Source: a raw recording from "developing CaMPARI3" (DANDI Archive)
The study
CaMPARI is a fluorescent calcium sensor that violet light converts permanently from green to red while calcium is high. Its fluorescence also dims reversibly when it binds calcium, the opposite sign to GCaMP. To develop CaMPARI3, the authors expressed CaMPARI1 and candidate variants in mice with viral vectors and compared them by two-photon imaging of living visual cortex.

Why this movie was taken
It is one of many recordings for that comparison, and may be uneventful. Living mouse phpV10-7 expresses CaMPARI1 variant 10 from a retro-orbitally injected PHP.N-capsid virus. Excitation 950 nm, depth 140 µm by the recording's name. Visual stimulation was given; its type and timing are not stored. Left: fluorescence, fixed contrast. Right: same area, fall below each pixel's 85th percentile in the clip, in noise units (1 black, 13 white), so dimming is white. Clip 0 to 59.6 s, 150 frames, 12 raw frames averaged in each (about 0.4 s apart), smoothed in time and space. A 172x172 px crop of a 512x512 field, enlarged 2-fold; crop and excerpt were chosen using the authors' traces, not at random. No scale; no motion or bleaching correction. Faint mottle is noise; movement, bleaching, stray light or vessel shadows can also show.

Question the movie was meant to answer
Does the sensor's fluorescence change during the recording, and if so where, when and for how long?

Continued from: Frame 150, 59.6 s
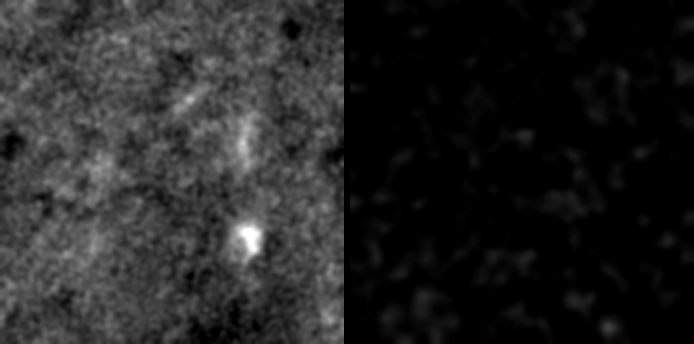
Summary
Neurons in the upper visual cortex of this living mouse carry CaMPARI1 variant 10, which dims as it binds calcium. Spikes open voltage-gated channels and let calcium in; pumps and buffers then remove it, and the sensor brightens again. One strongly expressing cell, probably a neuron, shows this cycle convincingly.

It starts near rest, then dims from about 3.6 to 10 s, with a plateau from 4.8 to 6.8 s. A faint dimming at 20.8 to 23.2 s, a little over half as deep, is doubtful. A second transient runs from about 26 to 30 s. The third and strongest begins at 34.4 to 34.8 s, peaks at 35.6 to 36.0 s, recovers only partly by 37.6 s, peaks again near 38.8 s and clears by 41.6 s. The cell then stays quiet to 59.6 s, apart from a slight dip near 57 s. Its crescent, probably cytoplasm beside a nucleus, recovers each time. Surrounding neuropil shows only weak dimming, scattered or field-wide, which tissue movement or blood absorption could explain.

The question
Yes, the sensor's fluorescence changes, but the movie answers the question only partly. Where and when are clear for one cell body. Relative to its surroundings, the cell loses roughly a quarter of its brightness in each of the first two events, nearly half at the third event's peak and over a quarter at its second peak. The third event is the best evidence: it reaches the map's ceiling from 35.2 to 36.4 s and lasts about 7 s. The tissue dims evenly by about 5% and shifts by less than half an original pixel at its onset, both too little to explain it, and its second peak comes without a consistent shift. The first two events last about 6 and 4 s and are less secure, because movement or focus change accompanied them. The quiet frames at 0.0 and 59.6 s show the baseline. True amplitude, kinetics, neuropil responses and any link to the stimulus remain unresolved.

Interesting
1. The bright cell's events are irregular, with onsets about 22 s and then 8 s apart, and the third has two peaks. This could mean clustered burst firing or changing input. I am confident of the third event's two peaks, but not of their cause. Cell-attached recording with logged stimulus times would test it.

2. Weak field-wide dimming precedes or accompanies each onset and is strongest at 35.2 s, but similar, weaker dimming at 20.4 and 56.4 s leads to no clear transient, and some persists from 41.6 to 44.8 s while the cell rests. Field and responding area also tend to dim together in two other recordings with this variant. It could be shared synaptic input, movement or blood absorption; in other work, even calcium-insensitive GFP in visual cortex dims during drifting gratings (PMC12119086). Confidence is low. A calcium-insensitive marker, vessel imaging and many more events would separate these.

3. Only the brightest cell responds visibly. Its neighbours may be silent, or express too little sensor for dimming to exceed the noise. With CaMPARI1 and CaMPARI2, only some visual cortex neurons dimmed during gratings (PMC9871923), so both are plausible, and a link between high expression and altered firing is only a guess. Comparing expression with evoked responses across many cells, alongside electrical recording, would test both.

